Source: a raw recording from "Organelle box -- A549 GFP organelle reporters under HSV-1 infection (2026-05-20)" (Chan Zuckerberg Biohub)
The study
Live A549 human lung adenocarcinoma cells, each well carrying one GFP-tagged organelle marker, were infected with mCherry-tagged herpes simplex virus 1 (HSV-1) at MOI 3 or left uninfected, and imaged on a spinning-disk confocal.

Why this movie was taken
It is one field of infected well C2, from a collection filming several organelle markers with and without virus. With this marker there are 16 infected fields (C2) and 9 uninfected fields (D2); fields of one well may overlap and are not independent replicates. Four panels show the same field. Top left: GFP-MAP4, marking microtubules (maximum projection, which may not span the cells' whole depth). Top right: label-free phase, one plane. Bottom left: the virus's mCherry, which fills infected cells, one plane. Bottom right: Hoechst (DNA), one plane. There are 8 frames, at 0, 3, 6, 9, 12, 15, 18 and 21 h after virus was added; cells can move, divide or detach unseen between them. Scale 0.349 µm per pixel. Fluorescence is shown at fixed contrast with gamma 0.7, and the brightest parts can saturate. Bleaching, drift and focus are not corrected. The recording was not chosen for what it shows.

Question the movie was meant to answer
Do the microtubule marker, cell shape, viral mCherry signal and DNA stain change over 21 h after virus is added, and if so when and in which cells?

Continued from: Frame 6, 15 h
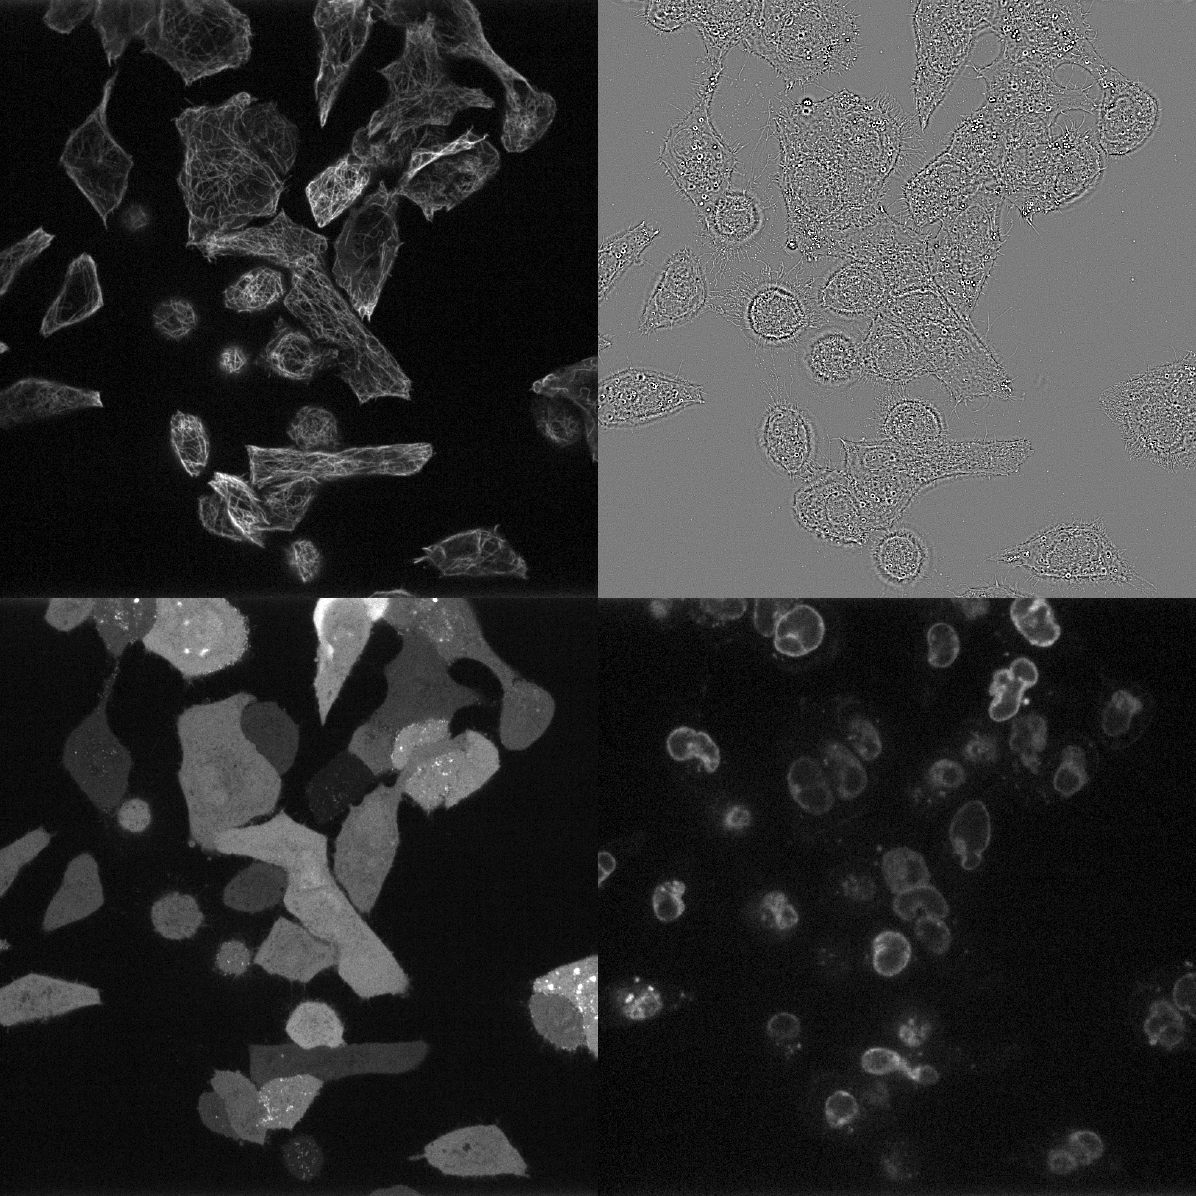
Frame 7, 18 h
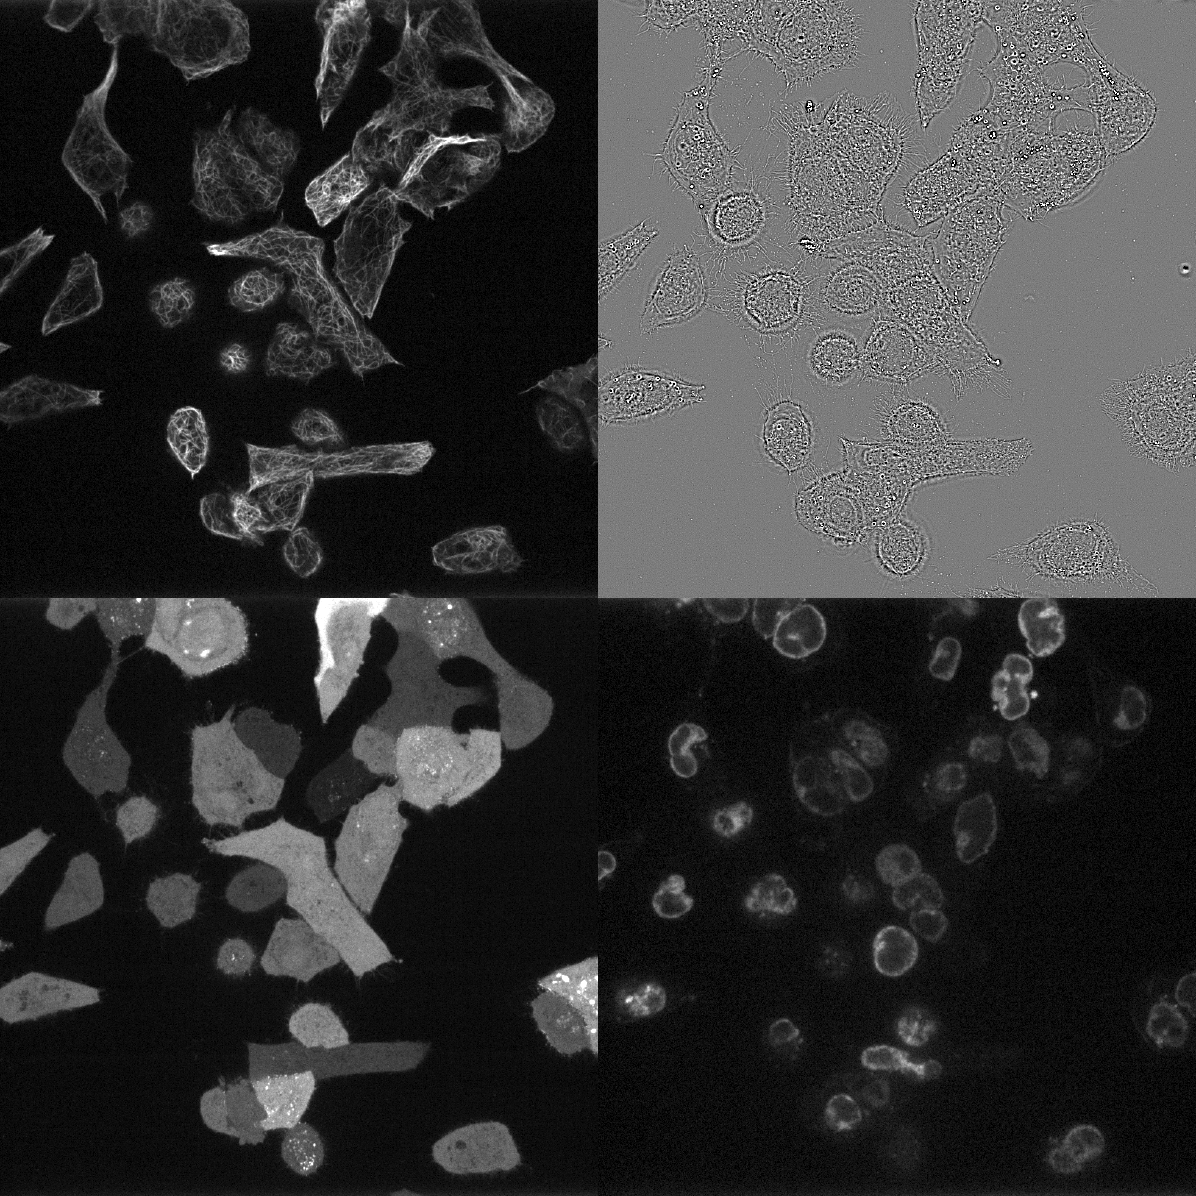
Infection continues to mature out of step while cells retract slowly and unevenly: mCherry has levelled off in about a third of the cells, including most rounded ones, but still rises by more than a tenth in the rest, strongly in late starters and in one lower-cluster cell that gains about 70%. The large upper-middle cell shows the clearest shape change: it gives up its long lower corner and straight edges, leaving fine retraction fibres, while its microtubules become a dimmer, curlier meshwork. Adhesions are probably failing as cortical tension pulls the margin inward. The lower-right cell likewise becomes blunt.

Microtubule withdrawal is not one-way. The triangular cell's perinuclear ring has opened into a broader meshwork, so withdrawal did not lead straight to rounding there. Two left-hand balls now look star-shaped in mCherry but remain round in phase; a plane nearer the substrate could explain this, so I would not call it respreading.

The lower-edge compact cell gains mCherry and brighter puncta, consistent with late or slow infection. The lower-left MAP4-bright cell remains compact without detectable mCherry. The dim strip across the U-shaped body has largely filled in, leaving fusion versus overlap unresolved. Rimmed and clumped nuclei persist.

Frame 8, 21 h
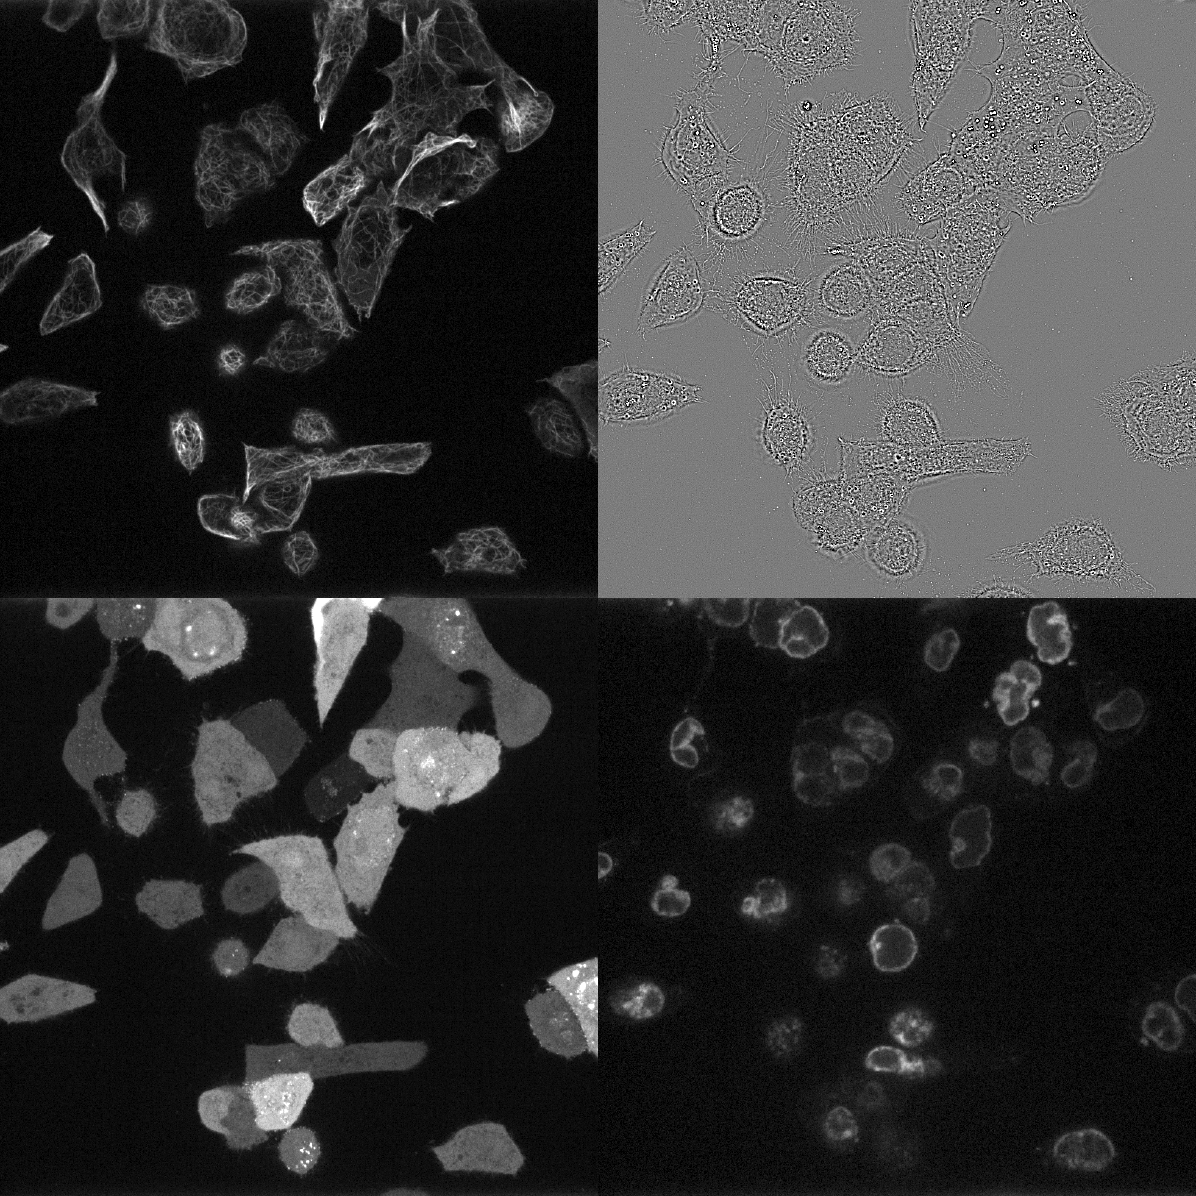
The infected cells are still retracting, but rounding proves partly reversible. The long mid-island cell, strongly mCherry-positive, pulls in both ends, most at its lower tip, and leaves a fan of fine retraction fibres. Its microtubules crowd into a shorter, curlier meshwork, probably because adhesions release under tension and the polymer buckles into the shrinking body.

One left-hand ball instead elongates, with pointed ends in phase, MAP4 and mCherry. Partial respreading is therefore real there by 21 h, although its upper neighbour stays round.

Diffuse mCherry has plateaued in more than half of the cells, but keeps rising by a quarter to a half in several late ones, including the U-shaped body, the cell below it and the small lower-edge cell, where puncta also brighten. Tagged viral product is probably still accumulating there. The U-shaped body's notch narrows to a cleft, leaving fusion unresolved.

The lower-left MAP4-bright cell narrows, still without detectable mCherry, and its Hoechst becomes speckled, perhaps through focus. Filaments persist throughout, so 21 h brings rearrangement and dimming rather than wholesale loss, unlike the ICP0-driven dismantling reported in Vero cells (PMC2882321). Uninfected fields are by now nearly confluent, without comparable retraction.

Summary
HSV-1 turns a spread A549 island into unevenly retracting cells that make viral product while keeping most of their microtubules. At 0 h, filaments fill flat cells, nuclei are textured and mCherry is absent. By 3 h cells contract and separate, while only the right-edge cell shows clear, faint mCherry. By 6 h mCherry is widespread but out of step, with puncta in the earliest cells; centrosome-like foci are less evident, and rimmed, hollow nuclei appear, consistent with replication compartments displacing host chromatin (as in PMC6832731). mCherry climbs through 15 h, probably as viral products accumulate; by 18 h about a third of cells have levelled off, while late ones still rise at 21 h. One cell divides by 3 h but is a single cell with a compound nucleus at 6 h, probably failed cytokinesis. Rounding begins in a few cells at 9–12 h and spreads by 15 h; others retract through 21 h, leaving fibres as adhesions probably release under tension. One ball partly respreads by 21 h. Microtubules rearrange into curved meshworks, edge bundles and perinuclear rings. Mean MAP4 signal falls about 40% from 6 to 21 h, for reasons (bleaching, focus, reporter or polymer loss) left open.

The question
All four readouts change. mCherry is absent at 0 h, faint at 3 h, common by 6 h and strong by 12–15 h, with the lower-left MAP4-bright cell at background throughout. From 6 h about a quarter to two-fifths of measured nuclei have rims brighter than their centres, against at most 5% in three uninfected fields; rims are mostly in mCherry-positive cells. Hoechst halves by 6 h here and falls similarly in two other infected fields, but by no more than about a quarter over 21 h in uninfected ones, so bleaching alone is unlikely. Cells contract from 3 h, before most mCherry, and round from 9 h. Uninfected fields instead spread from 74–82% to 97–100% cover, while this field stays near 62%. Shape change and rims therefore go with the infected well, though with one well each and poor cell-by-cell tracking of mCherry, the cause is not proved. Focus loss in the uninfected MAP4 images limits the microtubule comparison. Three-hour gaps limit timing and cell identity.

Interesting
Several of the brightest GFP-MAP4 cells show mCherry late, weakly or not at all. MAP4 brightness correlates weakly and negatively with mCherry at 9 h here (rank correlation −0.40, 27 cells) and in one other infected field (−0.30), but not in another (0.01). Excess MAP4 might slow capsid transport, but compact cells also look brighter. My confidence is low. Test early GFP against mCherry onset across all C2 fields, then vary MAP4 level and count capsids at nuclei.

The lower-left cell has a ring-shaped nucleus at 12–18 h without detectable mCherry, and the long lower cell's nucleus was rimmed at 6 h when its signal was barely detectable. Reporter may lag infection, or compaction (and in the long cell, failed division) may mimic rims. Moderately sure of the order, not the cause; stain ICP4, ICP8 and viral DNA, with uninfected compact cells as controls.

Thick bright microtubule bundles appear late in some mCherry-positive cells: along the U-shaped body from 15 h, and in the upper-left tapered cell and upper-right neck cell from 18 h. They could be stabilised microtubules or mechanical crowding. The bundles are clear, their meaning uncertain; stain acetylated tubulin and test nocodazole resistance.

